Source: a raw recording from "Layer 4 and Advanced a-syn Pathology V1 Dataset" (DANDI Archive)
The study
Alpha-synuclein preformed fibrils, which seed Lewy-like aggregates, were injected into mouse primary visual cortex (V1). Neuronal calcium was then imaged in vivo to follow layer 4 activity at 3-6 months and, in another mouse line, activity at an advanced stage of pathology.

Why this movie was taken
It is one of many recordings in the collection, not chosen for its content. It shows live Scnn1a-Cre:GCaMP8s mouse 1101, 3 months after injection; the file does not say whether it received fibrils or was a control. The run is labelled DG, read as drifting gratings; stimulus times are not stored. Two-photon imaging of GCaMP8s, targeted mainly to layer 4 excitatory neurons; it brightens when they fire and does not label aggregates. Left: fluorescence, fixed contrast. Right: same field, dF/F above each pixel's 30th percentile in this clip, black 0%, white +89%; fine speckle is noise, embossed edges are tissue motion. Imaged at 10 Hz; four raw frames averaged per movie frame (0.4 s), 150 frames, 0-59.6 s, an excerpt (raw frames 449-1048 of 1500). Rigidly aligned and smoothed; brief events are blurred. No bleaching correction stated. Scale not recorded; picture may be rotated or mirrored.

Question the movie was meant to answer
Which cells in this V1 field change in calcium signal during the visual stimulation run, when, and how are any changes distributed in space and time?

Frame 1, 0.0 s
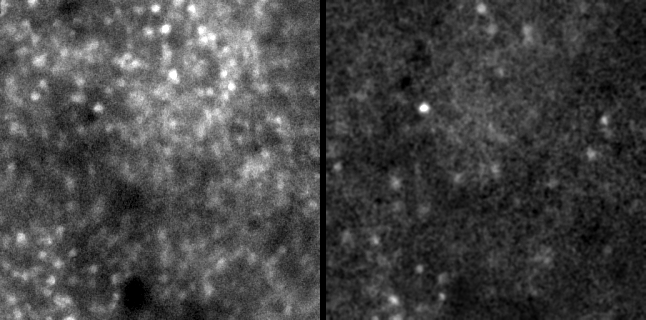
Layer 4 excitatory neurons of mouse V1 are the main cortical recipients of visual input from the thalamus, and they pass it on to other layers through recurrent local circuits. When one fires, voltage-gated channels admit calcium, which binds GCaMP8s and brightens the soma; the signal falls as calcium is pumped out and buffered, so each 0.4 s frame shows recent spiking rather than single spikes. In mouse V1, orientation-tuned cells are intermixed rather than grouped in columns, so a drifting grating should recruit scattered cells. The study asks whether seeded alpha-synuclein pathology changes this activity, but this animal's treatment is unknown and aggregates are invisible here.

At this moment few somata stand out. Only one compact soma-sized spot, beside a small dark gap, is strongly raised above its own baseline, so that neuron has probably been firing; its onset was not seen. A few scattered cells, including some in the lower group, are weakly raised. The haze between somata, probably neuropil plus out-of-focus fluorescence, is itself about 15% above baseline, so shared synaptic and dendritic activity may be under way. Many somata bright in raw fluorescence are near baseline in dF/F, so their brightness reflects indicator level or resting calcium, not current firing. The unlabelled dark oval among the lower cells is probably a blood vessel.

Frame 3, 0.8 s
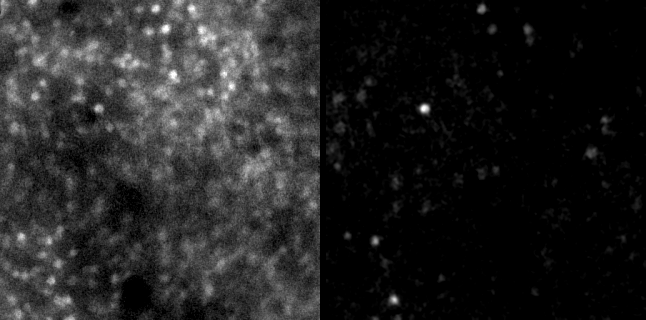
The neuron beside the dark gap keeps its calcium high for the whole 0.8 s. It may still be firing, because GCaMP8s signal from one brief burst would usually have declined noticeably by now. Two somata in the lower group, weakly raised at first, stand out more by 0.4 s and remain raised, consistent with new spiking in a few separate cells. Two weakly raised neighbours fade, so the group is not acting as a unit.

Between 0.4 and 0.8 s, the diffuse signal falls by about 17% in one step across nearly the whole field. I would not read this as layer 4 somata falling silent together. The cells keep their positions and relative texture, so a shift in imaging depth is an unlikely cause, and the loss is roughly proportional to local brightness. A synchronous end to neuropil activity fits, since neuropil signals in V1 are coherent over at least 200 µm [PMC5519560], but a change in laser power or in blood absorption would look similar. Modest somatic fades in this step are therefore ambiguous.

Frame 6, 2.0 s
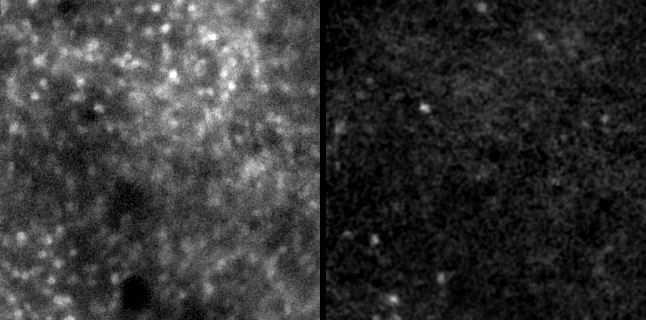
The neuron beside the dark gap now seems to be clearing calcium: its signal falls from 0.8 to 1.6 s, as expected when firing slows and pumps and buffers lower free calcium. The two raised somata in the lower group dim as well, as do several weakly raised cells elsewhere. Their slight recovery at 2.0 s is no larger than the rise around them, so it is not evidence of new firing. A soma beside the large vessel-like oval, already weakly raised at 0.8 s, does stand out from its surroundings at 2.0 s, probably from spiking.

The diffuse signal rises by about 15% across most of the field in one step, between 1.6 and 2.0 s. The cells neither move nor change their relative texture, so the tissue has probably not shifted in depth. Shared activity in neuropil, perhaps driven by a grating or arousal, is the better reading, although a brief change in excitation or light collection cannot be excluded.

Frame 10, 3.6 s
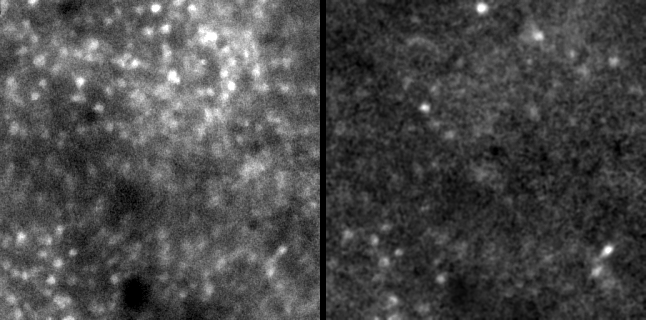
Different layer 4 neurons take turns rather than the population firing together, as expected if neighbours have mixed tuning, although no grating time is available to test this. At 2.4 s, two upper neurons brighten while the tissue around them dims, so a shared field-wide change cannot explain their rise; they probably spiked. One stays raised to 3.6 s, while its neighbour weakens. By 3.6 s, a neuron at the top edge, raised on and off since the start, has climbed again. Two adjacent spots on the far side of the large vessel-like oval from the lower group go from near baseline to about 40% within one frame, perhaps two cells or a soma with its process. Nothing else in the texture changes at that moment, so they probably fired rather than moved into focus.

The soma beside that oval stays raised through the 2.4 s dimming, strengthening the case for real firing.

The diffuse signal falls at 2.4 s, then climbs over 1.2 s to its highest level so far. The slow climb fits neuropil activity building up. The fall is abrupt, but the cells stay in register and in focus, which argues against tissue movement.

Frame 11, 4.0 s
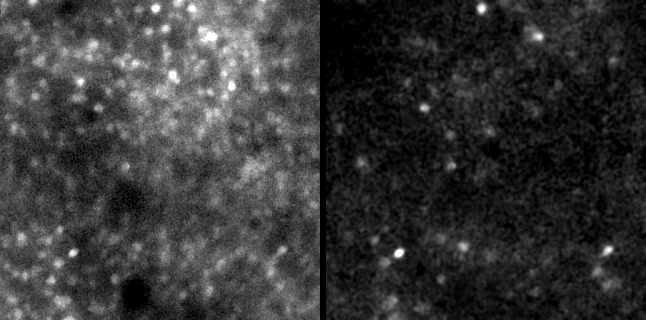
One layer 4 neuron in the lower group fires a strong burst: its soma goes from weakly raised at 3.6 s to one of the brightest in the field at 4.0 s, and it brightens in raw fluorescence too. Its neighbours stay level or fade, so this is a single cell being recruited, not the cluster. A few widely separated somata in the middle of the field and above the large vessel-like oval rise more weakly, probably from fewer spikes.

The top-edge neuron and the brighter upper neuron keep their calcium high. So does the brighter of the paired spots, which makes real activity more likely there, while its partner weakens.

Diffuse signal drops across nearly the whole field in this single step. The cells do not shift or blur with it, so neuropil activity that is ending fits better than a change in depth. The soma beside the oval fades with it, so its decline is ambiguous; the new risers oppose the drop.

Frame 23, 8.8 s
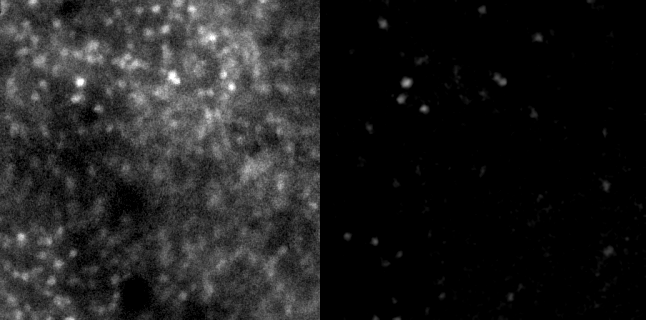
Layer 4 activity passes from the lower group to upper cells. By 5.6 s three more somata in that group join the earlier burster, now dimmer, and all then fade at different rates. These neighbours were recruited close together, so the earlier view that the group does not act together was too general. Shared input or similar tuning could explain this, though grating times are unknown. Scattered cells elsewhere rise too, including one beyond the vessel-like oval.

At 7.2 s a diffuse rise appears mainly among the upper cells. Its regional extent fits local neuropil activity better than a uniform depth shift, though tilt is possible. A paired spot there brightens, then by 8.0 s a neuron near the dark gap and its close neighbour do. All still stand out at 8.8 s while diffuse signal collapses nearly field-wide, so their firing is probably real, but fades elsewhere are ambiguous. The neuron beside the gap remains raised throughout, so the clearance proposed at 2.0 s was incomplete or followed by more spiking.

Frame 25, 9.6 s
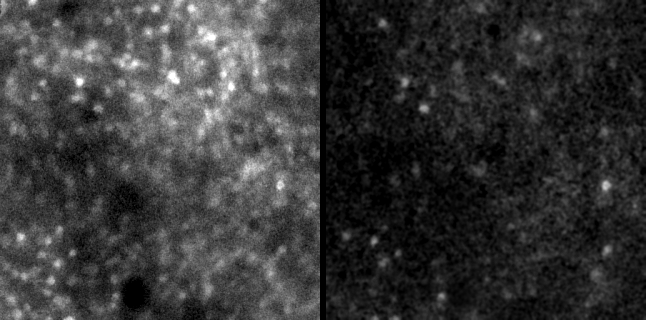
Calcium is now being cleared from part of the upper group while a separate layer 4 neuron fires, so activity moves again to a scattered cell. On the far side of the field, a weakly raised neuron brightens at 9.2 s and further at 9.6 s, also in raw fluorescence. It looks like a small ring, as expected when cytosolic indicator surrounds a largely dark nucleus. This stepwise, single-cell rise probably reflects continued spiking, since the cells around it show no change of focus.

The neuron near the dark gap and its close neighbour, recruited by 8.0 s, fade along with the paired spot. Because diffuse signal rises meanwhile, a field-wide dimming cannot explain these declines; firing has probably slowed. The neuron directly beside the gap also weakens but stays clearly raised, so neighbours are separating in time.

Diffuse signal returns first on the new burster's side, then nearly everywhere. This spread, with the cells in register throughout, favours neuropil activity over a depth shift. Weak risers elsewhere follow the diffuse signal and are ambiguous.

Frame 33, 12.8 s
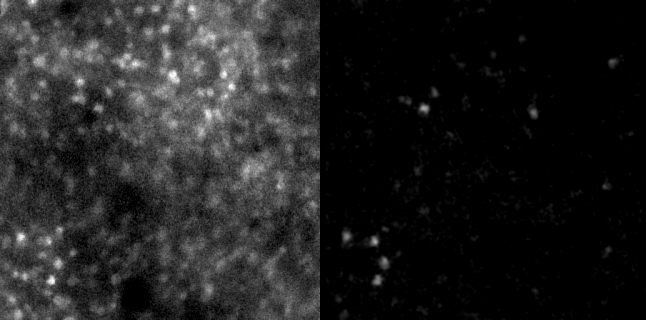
Layer 4 activity returns to the lower group while separate upper neurons also fire. Two neighbouring lower-group somata brighten sharply at 10.0 s, then two others strengthen by 11.6 s. All four remain raised at 12.8 s despite field-wide dimming. This second staggered recruitment supports shared input or similar tuning, without showing that a grating drove it.

Between 10.8 and 11.2 s, one neuron near the far edge and then another among the upper cells rise sharply, consistent with bursts, and decline over about 2 s. A thin oblique streak ending in a spot also appears at 10.8 s and fades by 12.4 s. It may be a neurite carrying calcium, as nothing else nearby changes focus.

The ring-like neuron holds its signal until 10.4 s and loses much of it by 11.2 s, so it is probably clearing calcium. The cell beside the gap stays raised throughout, fluctuating without a clear trend. By 12.8 s diffuse signal collapses while the somata keep their positions and relative texture, which favours a fall in neuropil activity over a depth shift; late fades are still ambiguous.

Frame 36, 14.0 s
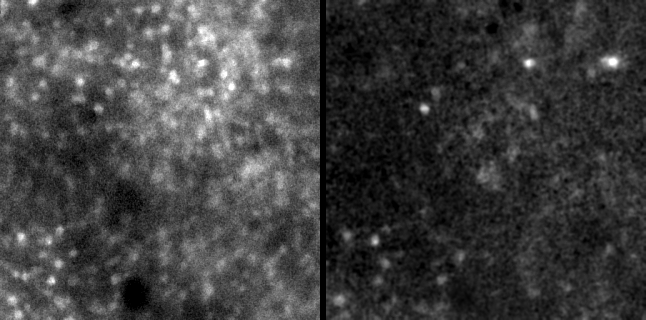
Two upper layer 4 neurons fire as activity in the lower group subsides. The neuron near the far edge is already raised at 12.8 s and steps up between 13.2 and 13.6 s, then holds, becoming one of the strongest signals in the field by 14.0 s as the surrounding haze brightens too. One burst followed by continued spiking would give this step and plateau; the signal beside it could be a process or an adjacent cell. The second neuron, among the upper cells, is weak at 13.6 s and bright at 14.0 s, far above the change around it, so a burst is likely.

In the lower group, three of the four recruited somata barely rise or even fall although everything around them brightens, so they are probably clearing calcium; one stays clearly raised. The neuron beside the dark gap also remains high.

The diffuse signal returns in two steps, at 13.6 and 14.0 s, with the cells in register and equally sharp. Neuropil activity therefore fits better than a depth shift. A few soma-sized spots fall below baseline meanwhile; they may be cells quieter now than in most of the clip.

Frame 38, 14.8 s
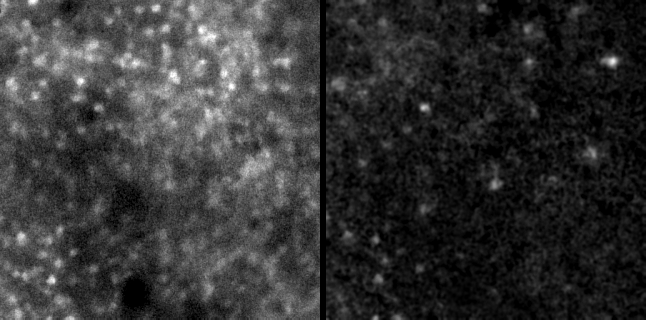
The brief burst and the sustained response in the upper layer 4 cells now separate. The second neuron, bright at 14.0 s, loses about half of its signal by 14.8 s, as expected if it fired briefly and is clearing its calcium. Its loss outpaces that of the neuron near the far edge, which dims only slightly in a darkening field and probably keeps spiking.

Two new sites oppose the falling diffuse signal. In mid-field, a broad haze narrows to a compact spot with a thin extension, perhaps a soma and dendrite. Nearer the far edge, a blurred patch strengthens, perhaps an active cell slightly out of focus.

In the lower group, the soma still clearly raised at 14.0 s now fades, while another nearby holds its signal. Diffuse signal falls most in the middle and lower field and persists among upper cells opposite the far edge. This unevenness, without any local displacement, fits neuropil activity that differs between regions, so modest fades are ambiguous.

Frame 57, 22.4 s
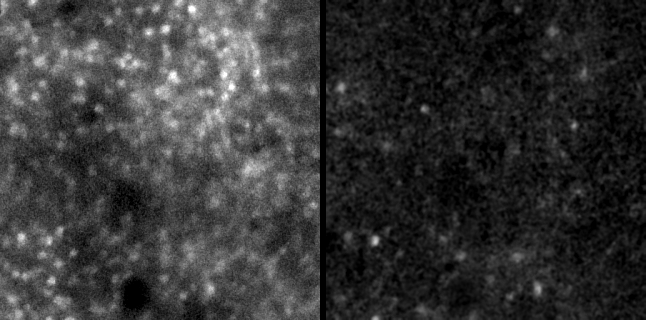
Two layer 4 neurons sustain their responses while a separate upper group is recruited and falls quiet. A lower-group soma, weak at 14.8 s, is strongly raised by 16.0 s and remains so to about 22 s, probably through repeated spiking; this is the same soma that was raised at 0.8 s and in both lower-group episodes. The neuron beside the dark gap stays high too and is weaker by 22.4 s as calcium clears. Near the top edge, cells brighten by 16.0 s, and upper neighbours join by 18.4-20.0 s. Around 20.0 s the gap neuron's neighbour and a mid-field pair also stand out; most have faded by 22.4 s. The far-edge neuron loses its sustained signal, while a soma beyond the vessel-like oval rises in both measures.

At 16.8-17.2 and 20.8-21.2 s the diffuse signal collapses nearly everywhere, yet somata keep their positions and sharpness. With the lows near 0.8-1.6, 4.8, 8.8 and 12.8 s, this makes a 4 s rhythm. Five gratings runs of this collection, from four mice, dim at nearly the same point of each 4 s cycle, while this mouse's spontaneous run has only a weaker one. Stimulus-locked neuropil activity is therefore likely. Dimming in proportion to local brightness argues against leaking screen light as the main cause.

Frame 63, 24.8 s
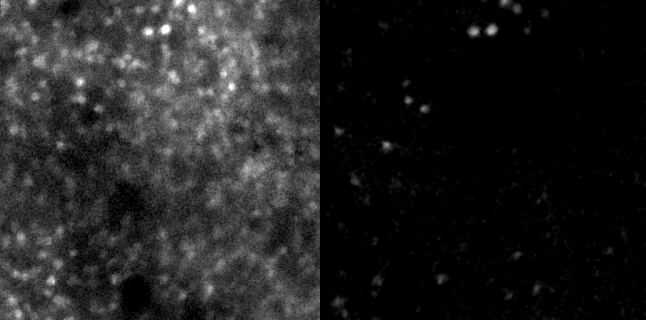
Two neighbouring layer 4 neurons near the top edge fire in sequence. One is faint at 22.8 s and strong at 23.2 s, and its partner catches up by 23.6 s. Both brighten in raw fluorescence and stay high for over a second, so repeated spiking is likely. Around the dark gap, the persistently active neuron strengthens again at 23.2 s as its close neighbour joins, and by 24.0 s a third cell next to them and another further below are clearly raised. Onsets 0.4-0.8 s apart are far longer than synaptic delays between neighbours, so a shared drive that reaches each cell's threshold at a different time, for instance as a grating drifts across their receptive fields, fits better than one cell exciting the next. The lower-group soma active at 22.4 s meanwhile clears its calcium.

Diffuse signal jumps for one frame at 23.6 s, when embossed streaks show a brief tissue jolt, then sinks to its lowest by 24.8 s. That low fits the 4 s rhythm; the 22.8 s dip and 23.6 s jump do not. The active somata still stand out, though their late dimming is ambiguous.

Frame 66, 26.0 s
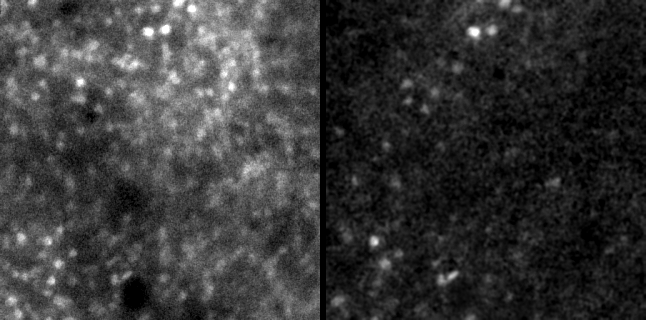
Layer 4 activity shifts back to the lower group as calcium clears from some upper cells. One lower-group soma is faint at 25.2 s, rises at 25.6 s and is strongly raised by 26.0 s, also in raw fluorescence, while a neighbour follows more weakly. This is probably fresh spiking in individual cells.

The top-edge pair separates: one neuron strengthens, probably still firing, while its partner holds level against a rising background and so is probably losing calcium. The two stronger cells near the dark gap and the one further below also lose signal, though the weaker third cell holds or rises slightly. The gap neuron is now only weakly above its surroundings, the lowest since the start.

Diffuse signal stays low through 25.2 s, then returns field-wide over two frames. This low again fits the 4 s rhythm, so stimulus-linked neuropil activity is the likeliest cause. Beside the vessel-like oval, an elongated structure climbs over the same two frames, perhaps a soma with its process; the surrounding texture does not change, so it is probably active rather than moving into focus.

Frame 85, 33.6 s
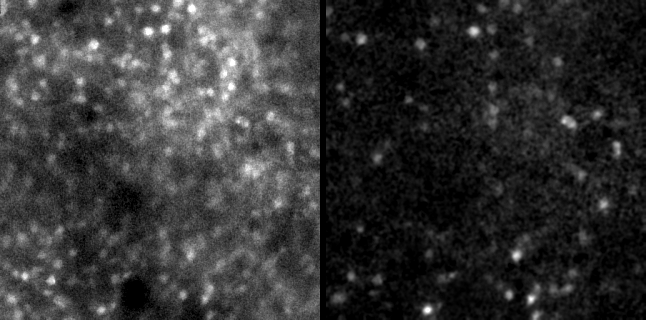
Layer 4 now recruits a much broader, scattered set of neurons, mainly on the far side of the field and beyond the vessel-like oval. Few of these cells stand out at 28.4 s. By 29.6 s many do, including two upper neurons, an elongated spot near the far edge and several somata beyond the oval. Such close onsets suggest shared drive, perhaps a grating or arousal. The strongest exceed baseline by more than 50%, also in raw fluorescence, and then decline singly, so they have probably fired. The tissue, however, starts to deform slowly from about 29 s, most in the lower half, so weaker newcomers there may be moving into focus.

The cells then diverge: the two upper neurons fade by 32.4 s, while the far-edge spot dims by 30.8 s and is strong again by 32.0 s. One neuron near the dark gap is bright only from 30.4 to 32.0 s, and a soma beside the oval jumps at 31.2 s and stays strong. From 33.2 s a double spot appears where one fading neuron lay, probably a neighbour joining it.

The top-edge partner recovers by 27.2 s, while the long-active lower-group soma peaks near 26.8 s and is quiet by 30 s. The 32.4-32.8 s low falls on the 4 s rhythm; the one due near 28.8 s is barely visible.

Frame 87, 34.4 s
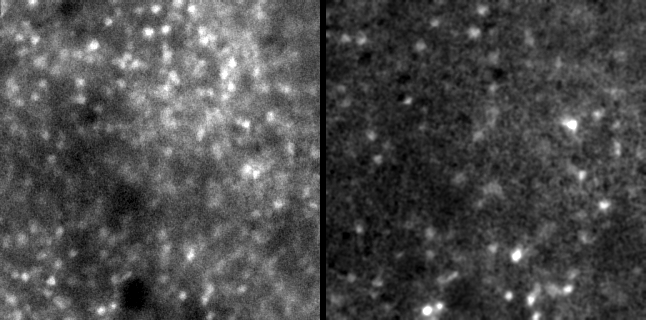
One member of the adjacent upper pair now fires strongly. At 33.6 s both somata are raised; by 34.0 s one outshines its partner, and by 34.4 s it dominates, also in raw fluorescence. Its rise starts before the diffuse signal returns, so continued spiking is likely. The taper toward its partner could be a dendrite or the partner's remaining calcium.

Beyond the vessel-like oval, one soma strengthens as others stay active, and a small spot appears beside the raised soma next to the oval, perhaps a newly recruited neighbour. Meanwhile a bright neuron near the top edge, the elongated far-edge spot and two lower-group somata fade against the rising background, so most are probably clearing calcium.

The diffuse signal stays low at 34.0 s, then rises nearly field-wide. Neuropil activity or screen light could contribute, but the oval sharpens and several soma-sized spots among the upper cells drop below baseline, so tissue movement probably adds to this step and makes late single-frame changes ambiguous.

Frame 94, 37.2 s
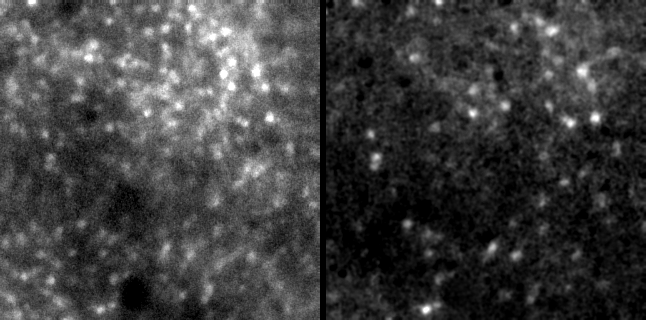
Layer 4 enters the strongest and longest field-wide activation so far: diffuse signal stays at its highest level of the movie to this point from 34.4 to 36.8 s, with many cells raised. The tissue also deforms most in this period, so a bout of movement or arousal is a plausible common cause; layer 4 excitatory cells are modulated by locomotion much as layer 2/3 cells are [PMC5030095], but running was not recorded here.

The adjacent upper pair is strong in both members by 34.8 s, so the taper at 34.4 s was more likely the partner's calcium than a dendrite. One then fades from 36.4 s, while the other dips and is strong again by 37.2 s. A nearby soma, weak at 34.4 s, strengthens from 34.8 s and is brightest at 36.4-37.2 s. Nearer the top edge, one neuron rises at 35.2 s and fades by 36.4 s as its neighbour brightens. Two more upper cells rise at 36.4-36.8 s, and another with thin extensions at 37.2 s. Shared drive with different onsets could give this relay, but raw cell outlines change as well, so the later newcomers may be moving into focus.

Beyond the vessel-like oval, several somata fade; beside it, one of the pair outlasts the other. At 37.2 s diffuse signal drops, most away from the upper cells, but stays above its usual level.

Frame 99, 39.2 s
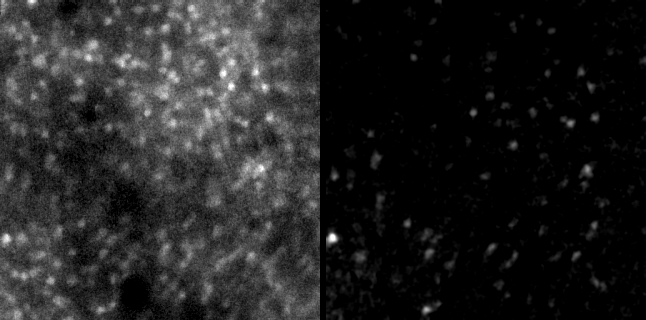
Activity in the upper layer 4 cells winds down while one new neuron clearly fires. Two upper somata peak at 37.6 s and then fade over about a second, probably as firing slows and calcium is cleared. The soma with thin extensions fades from 37.6 s, leaving two weak spots. On the far side, an oblique streak at 37.6 s gives way to a bright soma by 38.4 s. Several other cells in the lower and far field take on similar oblique outlines in raw fluorescence, so tissue moving into focus explains the streak better than a neurite carrying calcium. At the margin of the lower group, a neuron not evident at 38.4 s jumps at 38.8 s and stays strong at 39.2 s, also in raw fluorescence, so it probably fired a burst.

By 39.2 s diffuse signal has fallen field-wide by about 14% in one step, without a matching jump in cell position, so the long field-wide activation seems to end here. Coming between two troughs of the 4 s rhythm, this drop is probably not the rhythm itself. The many faint elongated spots left in the lower and far field are probably residual displacement of the tissue rather than newly active cells.

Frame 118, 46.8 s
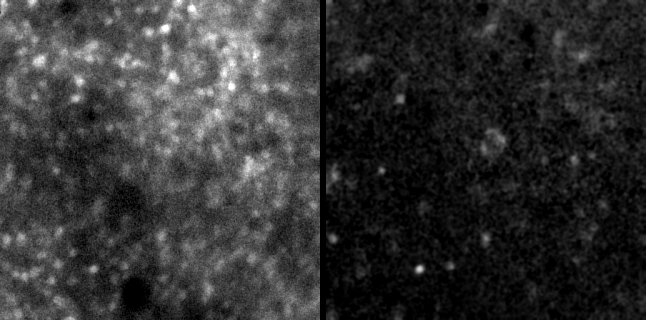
Layer 4 goes largely quiet while a few neurons keep firing. Most scattered upper and far-side cells lose their signal by 41.6 s, probably clearing calcium, although generally low diffuse signal and tissue that is still settling could exaggerate the loss. The neuron at the lower group's margin stays strong to 44.0 s, longer than a single brief burst would explain, and is faint by 45.6 s. Another soma, between that group and the dark gap, rises at 42.0 s, stays high to about 44.4 s and is weak by 46.8 s. A third, near the vessel-like oval, climbs from 41.2 s with a further step at 45.2 s and is strongest at 46.4 s, probably through continued spiking.

Diffuse signal stays low through 45.6 s with only slight recoveries; the 4 s rhythm is at its weakest here, as if little of the neuropil followed it. It returns field-wide by 46.8 s. A soma near the gap then stands out, perhaps newly firing. A ring several somata wide appears too: it may be active neuropil or a defocused cell. The texture around it hardly changes, so a depth shift is unlikely to have produced it.

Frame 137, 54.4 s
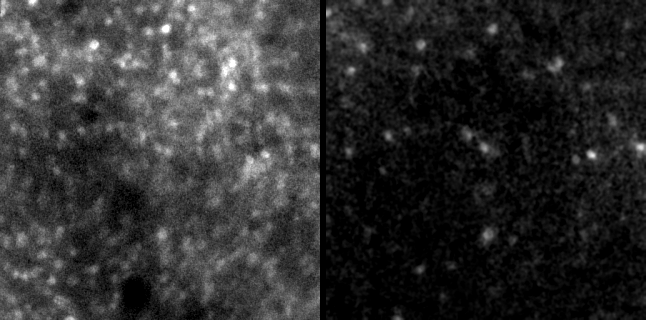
Layer 4 activity falls to a low point and then rebuilds in scattered neurons, mostly upper and far-side cells. At 49.2 s the diffuse signal is nearly black across the field, yet somata in raw fluorescence keep their positions and texture. This fits less neuropil activity better than a large depth shift, and hides how many cells truly fell silent. The lows at 48.8-49.2 and 52.8 s fall on the 4 s rhythm again. The soma near the vessel-like oval stays visible at 49.2 s, strengthens again at 50.4-50.8 s, then fades gradually to 54.4 s, probably as firing slows.

In a far-side pair, one neuron is raised first. Its neighbour joins at 50.4 s, dominates from 50.8 s, weakens by 52.8 s and is strong again by 54.4 s, while the first fades. Near the top edge, two adjacent somata are strong by 52.0 s, also in raw fluorescence; one loses its calcium by 53.2 s while the other stays raised. By 54.4 s several upper cells and one at the far edge join, consistent with shared drive.

The ring seen at 46.8 s breaks up by 48.0 s, and a compact soma later stands out at its margin, so a single defocused cell now seems less likely.

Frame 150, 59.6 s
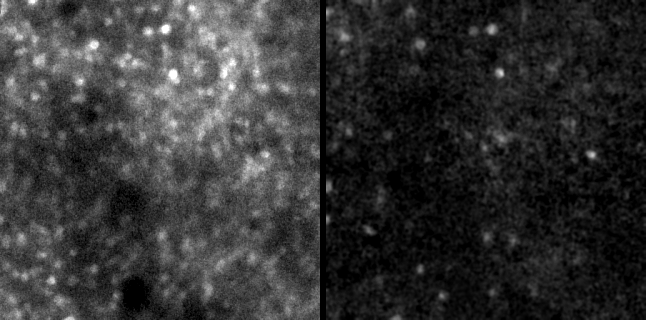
The active set of layer 4 neurons turns over again. The strong far-edge neuron loses signal from 55.6 s and several upper cells follow, probably clearing calcium. Beyond the lower group, an upper cell opposite the far side flares at 56.0 s within a haze already present there. That haze survives the field-wide collapse at 56.8 s, so local neuropil or defocused cells were probably active; it is gone by 58.0 s.

In the far-side pair, the dominant neuron fades by 56.8 s, rises from 58.4 s and is strong at 59.2-59.6 s while diffuse signal falls, so it has probably fired again. One upper neuron, moderately raised at 58.0 s, is strong by 58.4 s and stays raised, also in raw fluorescence. The top-edge pair brightens together at 58.4 s, then weakens. Two lower-group cells, raised by 58.0 s, also fade.

Somata stay in place through the collapse, arguing against a large depth shift, and the 56.8-57.2 s low falls on the 4 s rhythm that other gratings runs share. Across the clip, activity remains sparse and rotating, sometimes clustered locally; without the identity of each grating or the treatment, neither tuning nor pathology can be inferred.

